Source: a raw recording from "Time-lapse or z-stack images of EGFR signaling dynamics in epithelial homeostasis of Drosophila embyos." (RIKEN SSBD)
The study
Olympus FV1000 confocal recordings of Drosophila embryos from about stage 10-12 onward, made to ask how EGFR-ERK signalling and contact with the vitelline membrane bear on epithelial integrity. The collection includes control and zygotic Egfr[f24] mutant embryos, intact or laser-wounded, cultured mutant tissue fragments, and embryos with an ERK FRET sensor.

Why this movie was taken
It is a control, with a companion movie of an Egfr[f24] mutant in the same view. One living whole embryo is seen from the ventral side, head to the left (inferred). The starting stage was not recorded (about stage 10-11, inferred). No wounding or other treatment is stated for this file. Grey is Par6-GFP, a marker of apical epithelial cell junctions, the only channel recorded. Each frame is a maximum projection of 26 planes 1 µm apart, so depth is lost; 0.75 µm/pixel. There are 72 frames, one every 5 min, 0 to 355 min; 0 is the first frame, not a developmental stage. One wholly black frame is a missing file. The focus range was shifted during recording. Smooth surface haze is probably vitelline membrane autofluorescence (inferred). Light smoothing, fixed contrast (gamma 0.7), no bleaching or drift correction.

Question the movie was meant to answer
How do the ventral surface epithelium and its junction signal look over about six hours in a control embryo, as a reference for the mutant?

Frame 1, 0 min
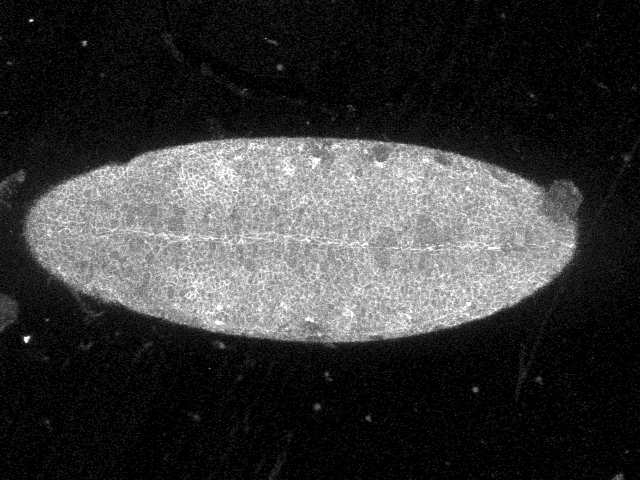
The ventral ectoderm of this embryo forms a continuous single-layered epithelium beneath the vitelline membrane. Each cell is joined to its neighbours by an apical belt of junctions, where Par6 works with aPKC to maintain apical identity. Par6-GFP therefore outlines cell apices and reports where that polarity is organised. In other work, midline cells release the EGFR ligand Spitz, and EGFR-ERK signalling patterns the ventral ectoderm and keeps epidermal cells alive [PMC6231689]. At these stages the sheet must stay sealed while its cells divide, neuroblasts leave it, and tracheal pits and segmental furrows fold it. This control asks how a sheet with intact EGFR copes over six hours, for comparison with the mutant.

At the start the sheet is intact: a fine junctional mesh covers the surface without a visible gap. Along the ventral midline, Par6-GFP is concentrated in a thin, nearly continuous line, where the left and right ectoderm meet; narrow, closely packed midline apices or a shallow groove would both produce this in projection. Small dim blocks of cells beside this line may lie slightly deeper or be rounding to divide; they are too faintly outlined to tell. A pair of patches with brighter, clearer outlines, one on each anterior flank just ahead of the trunk, has the position of the salivary gland placodes and is probably their first sign, although cells dividing together could look similar. Evenly spaced dim spots along one flank could be early tracheal pits, but a single frame cannot establish that. An extended germ band at about stage 10–11 fits this view.

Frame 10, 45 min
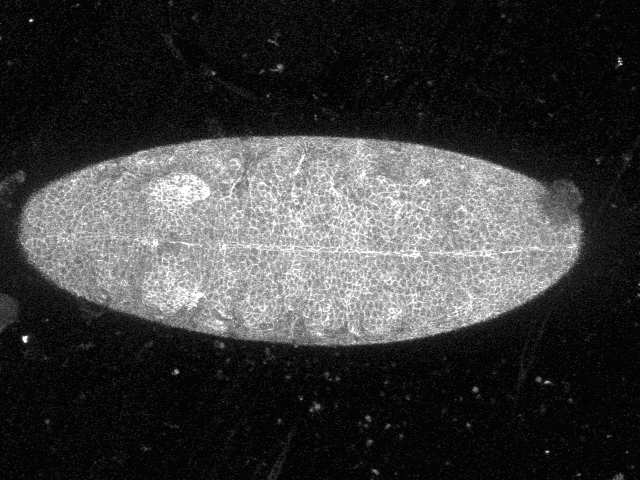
The salivary gland placodes take shape in this interval. Over 45 minutes each patch on the anterior flank becomes a sharply bounded, paired disc, and Par6-GFP rises along its cell outlines relative to the neighbouring ectoderm. The signal is strongest in tightly packed apices at the posterior edge, and one disc is more compact than its partner. In other work, myosin constricts placode apices near the dorsal-posterior corner to start invagination, and apical polarity proteins such as Crumbs appear there early [PMC8612734]. The same is probably beginning here: a small Par6-rich point already marks that corner in both discs, though projection hides depth and no clear opening is visible. Midline EGFR signalling is known to assign ventral placode cells to the duct.

Transverse creases also deepen along the lateral ectoderm, probably early segmental furrows or tracheal pits. The trunk outlines become clearer than at the start, partly perhaps through focus, and the dim blocks beside the midline are gone. The whole ventral sheet, placodes included, slides about 12 µm headward. The midline line persists and the sheet shows no tear, consistent with stage 11.

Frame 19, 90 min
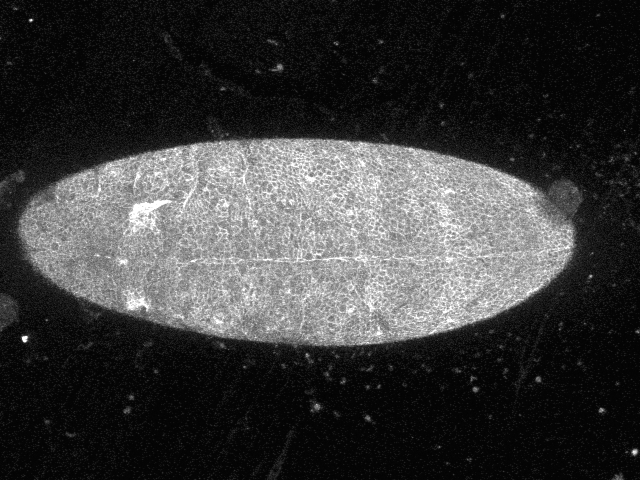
The salivary gland placodes are now invaginating, which supports the earlier inference. A compact streak of Par6-GFP projects from each placode's posterior, lateral corner by 50–60 min while the disc at the surface shrinks to a small, irregular patch. This streak is probably the apical lining of the new secretory tube, with apices that constrict and sink in sequence from that corner. The two sides start within minutes of each other. On one side the streak then lengthens and tapers backward; on the other, which is turning toward the embryo's edge, it shortens and a dark dimple marks the corner by 90 min. A different viewing angle probably explains this, since projection cannot show depth. The surrounding sheet shows no tear.

The placodes, the spot of signal on the midline between them and the lateral creases keep shifting headward together, now faster: roughly 27–33 µm in this interval, more than twice the previous one. Early germ band retraction probably explains this, because it draws ventral ectoderm forward as posterior segments come around the tail; the tail itself is out of view. The midline's sideways shift suggests slight rolling as well. The lengthening transverse creases now favour segmental furrows. Larger, rounder apices appear in small groups among smaller ones on the flanks, and may be cells rounding to divide, but the mesh as a whole shows no clear change in cell size.

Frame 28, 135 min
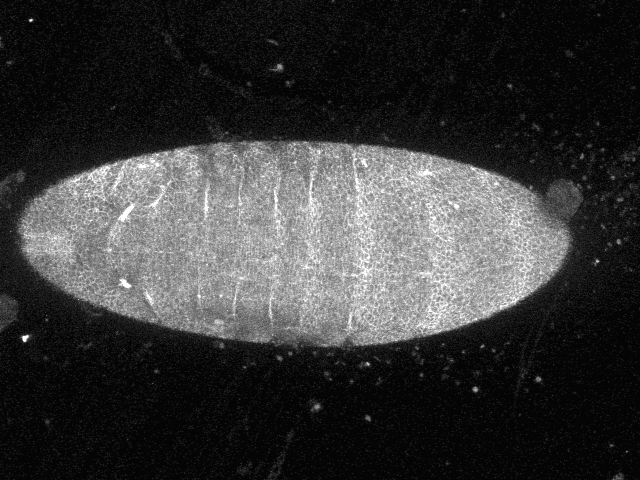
The germ band is clearly retracting, which firms up the earlier inference. Segments enter from the tail side and travel headward while shortening along the body axis: one furrow advances roughly 55 µm between 100 and 135 min, slowing toward the end, and the spacing behind it falls by about half, from about 50 to 26 µm. In other work, the amnioserosa helps drive retraction as segment cells change shape, and Egfr mutants often fail at this step [PMC6945037], making this a useful reference.

Segmental furrows form in head-to-tail order. Bands of cells with strong Par6-GFP outlines sharpen into narrow creases, first on both flanks and only partly toward the midline. Apices are probably folding inward there, though projection hides the depth. The midline line breaks into short dashes, perhaps because its cells rearrange or sink, or because focus shifts.

The salivary placodes shrink further, to a slim streak on one side and a compact spot on the other, consistent with nearly complete internalisation. The surface shows no tear despite this deformation.

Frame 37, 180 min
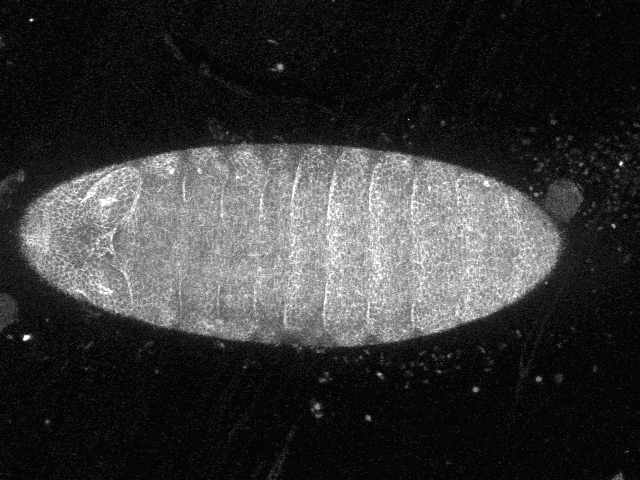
Germ band retraction is nearly finished, and the embryo now probably resembles stage 12–13. A more posterior abdominal boundary moves about 40 µm headward between 135 and 150 min, then only about 5 µm by 180 min. Abdominal furrows sharpen in head-to-tail order, each starting on the flanks. In mid-abdomen they now nearly cross the ventral side, and segments settle at a regular spacing of roughly 31 µm. The apical mesh of the posterior segments also becomes finer, probably because apices shorten along with their segments, although focus may contribute.

The head now reshapes as the trunk slows. Paired lobes, probably gnathal, move from the flanks toward the ventral midline and headward, and a deep fold separates them from the thorax. The anterior trunk furrows keep creeping headward, so early head involution is likely. The salivary streaks disappear by about 160 min, consistent with internalisation, though folding tissue could hide them. The Par6-rich arc that joined the two salivary sites across the midline then closes into a small wedge of outlined cells where the folds meet; it may include the future common duct opening, though Par6 cannot identify it. No tear opens in the epithelium.

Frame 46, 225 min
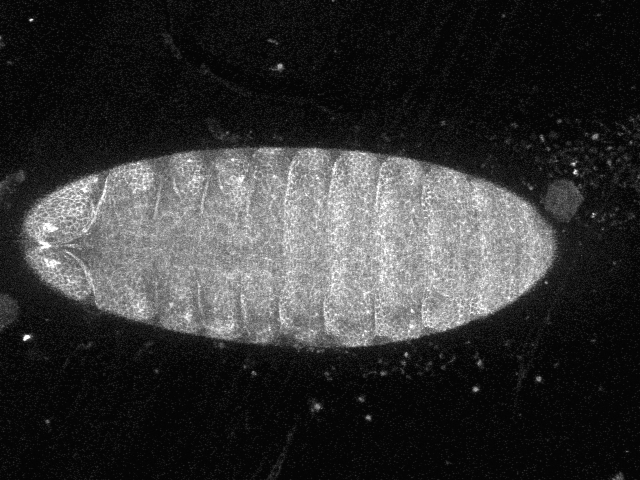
Head involution now dominates, supporting the earlier inference. The paired gnathal lobes swing ventrally and headward until they nearly meet at the anterior tip, their Par6-rich patches closing from about 64 to 25 µm apart while advancing about 40 µm. The tissue between them gathers into a bright midline cord that advances roughly 10 µm in the first 15 minutes, then about 40 µm in the next 30. The head ectoderm ahead of the lobes disappears from the ventral face, probably rolling toward the mouth, though projection hides the depth. The patches may be sensory organ primordia, but Par6 alone cannot say.

The trunk is lengthening again: anterior furrows move up to about 20 µm headward, one mid-abdominal furrow stays nearly fixed, and those behind it move 4–8 µm tailward, widening mid-abdominal spacing to about 36 µm. The receding head could pull the anterior trunk, but the tailward movement suggests segments also relax after retraction. Thoracic creases remain confined to the flanks, and the epithelium shows no tear.

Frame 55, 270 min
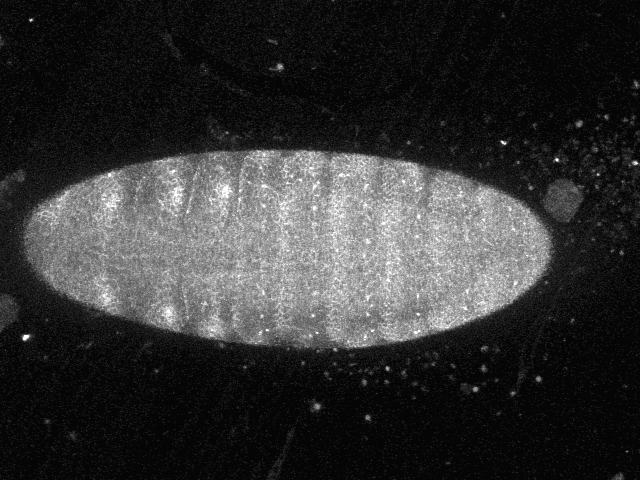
Head involution carries the gnathal lobes off the ventral face: the Par6-rich midline cord and both bright patches vanish by about 235 min, the lobes' cell outlines shrink toward the tip soon after, and their sharp rear fold is gone by about 250 min. They probably roll into the mouth region, though the projection cannot follow them. Thoracic ectoderm fills the space, with displacement graded from roughly 23 µm headward in the first segment to about 10 µm in the third, as if pulled from the front.

Three pairs of thoracic patches become more compact and Par6-rich. Their one-per-segment position suggests leg primordia with packed or narrowing apices, though Par6 does not identify their fate.

The sharp abdominal creases fade into broad Par6-dense bands spaced about 39 µm apart, so the segments probably flatten as the trunk lengthens; focus may contribute. Small puncta become numerous from about 240 min, repeating by segment on both sides. They are probably forming sensory organs, although dying cells are possible. No tear is visible.

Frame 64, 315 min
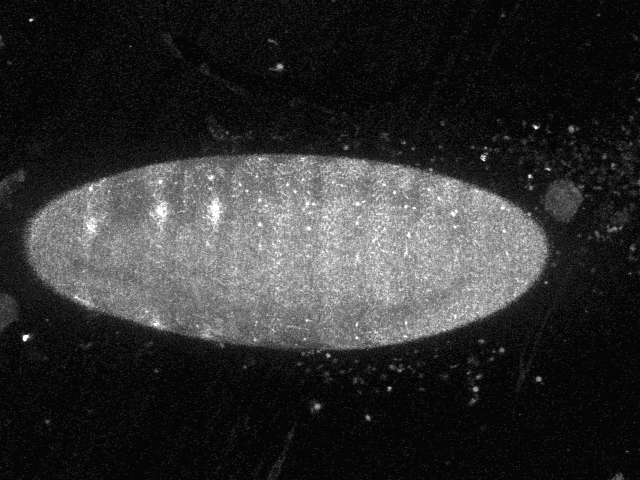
The thoracic patches condense further, which fits the leg-primordium reading. On the flank that stays in view, each group of outlined cells becomes a small knot about 10 µm wide along the body axis, and its Par6 contrast rises until about 300 min. The first segment changes most, narrowing by about a third; the other two mainly brighten. Their cells are probably packing and narrowing their apices, perhaps with early inward bending, though projection hides the depth. In other work, cells at the centre of each leg primordium form the Keilin's organ, a larval sense organ [PMC6162442], so a knot could also mark those precursors. The fine creases behind the patches fade as this happens.

Thoracic displacement remains graded, from about 13 µm headward in the first segment to 5 µm in the third, consistent with continued pull from head involution. From about 285 min, however, much of the abdomen also moves 5–8 µm headward, at least as far as the third thoracic segment, so a pull that simply fades tailward does not explain everything. Both thoracic rows also shift sideways in the same direction, one toward mid-view and the other to the edge, so the embryo is probably rolling and the rows are not converging.

In the abdomen, the Par6-dense bands fade. Puncta stand out more and keep their segmental rows, which favours sensory organs over dying cells; haze or focus may weaken the mesh. No tear is visible.

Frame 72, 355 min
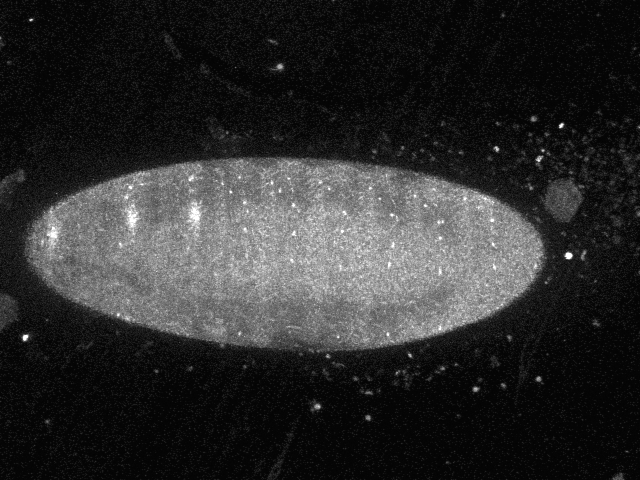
The ectoderm keeps sliding headward, with late head involution probably still pulling its front, and the abdomen now moves faster too. The first thoracic knot travels about 28 µm and closes on the anterior tip, the second about 22 µm and the third about 15 µm. The first speeds up from roughly 0.5 to 0.8 µm/min. The knots move about 6–7 µm further apart, so the thorax stretches. Most abdominal puncta advance about 11 µm but keep their roughly 37 µm spacing, so the abdomen moves nearly as a block. The embryo's outline does not shift headward with them; it shrinks slightly, so some of the motion near the ends may reflect a change in imaging depth.

The thoracic knots stay compact and Par6-rich, so their cells probably remain tightly packed. Rolling continues: the opposite thoracic row slips over the edge. The puncta persist in segmental rows, further favouring sensory organs over dying cells.

No tear is visible in this control at the end, after retraction, furrowing and head involution. However, haze and focus hide much of the mid-ventral mesh, so small defects there cannot be excluded.

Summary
The ventral ectoderm is a single sheet whose apical junctions, outlined by Par6-GFP, hold it together while segments and organs reshape it. At 0 min it forms a fine mesh with a bright midline seam and faint paired salivary placodes. These sharpen by 45 min and probably invaginate from their rear corners from about 50–60 min, leaving the surface by about 160 min. Germ band retraction, clear by 100–135 min, carries abdominal segments headward and shortens them; furrows sharpen in head-to-tail order and movement slows by 180 min. The gnathal lobes then converge and leave the ventral face between 235 and 250 min, probably through head involution. Thoracic ectoderm moves forward, and segment spacing widens from about 31 to 39 µm. Between about 240 and 300 min, paired thoracic patches condense into Par6-rich knots, probably leg primordia, while segmental puncta, probably sensory organs, become prominent. By 355 min the first knot has nearly reached the anterior tip. No tear appears.

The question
The movie answers this partly. In this control, the ventral epithelium shows no tear through retraction, furrowing and head involution, and its junctional signal moves from a nearly uniform mesh to placodes (45–90 min), furrows (135–180 min), then thoracic knots and puncta (270–355 min). The frames at 0, 90 and 180 min show this best. From 270 min, focus, haze or real junctional change weakens the mesh. The embryo's visible outline also shortens by roughly 5%, so imaging depth or tilt may have changed. Fading is therefore not evidence of Par6 loss, and small late defects could be missed. This one control embryo cannot by itself show that EGFR maintains integrity.

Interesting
1. Abdominal segments lengthen again after retraction: spacing is about 31 µm at 180 min, 36 µm at 225 min, 39 µm at 270 min and 37 µm at 355 min. They may relax while head involution pulls the thorax; tissue behind a fixed mid-abdominal furrow moves tailward at first, so a pull from the front cannot be the whole cause. The lengthening is fairly certain, the cause is not. Laser cuts between head and thorax, with recoil and cell-shape tracking, would test this.

2. Thoracic patches condense into Par6-rich knots between about 240 and 300 min. Leg precursors may narrow their apices or begin to bend inward, or the knots may mark Keilin's organ precursors at their centres. I am fairly confident of the leg-field position but not of the exact cells or mechanism. A Distal-less reporter with myosin imaging and optical sections would test both.

3. The midline Par6 line is nearly continuous at 0–90 min, breaks into dashes by 135 min and is largely lost by 180 min. Midline cells may leave the surface or remodel their junctions, but focus is a strong alternative, so confidence is low. A single-minded-driven membrane marker, followed in depth in control and Egfr mutant embryos, would distinguish these.

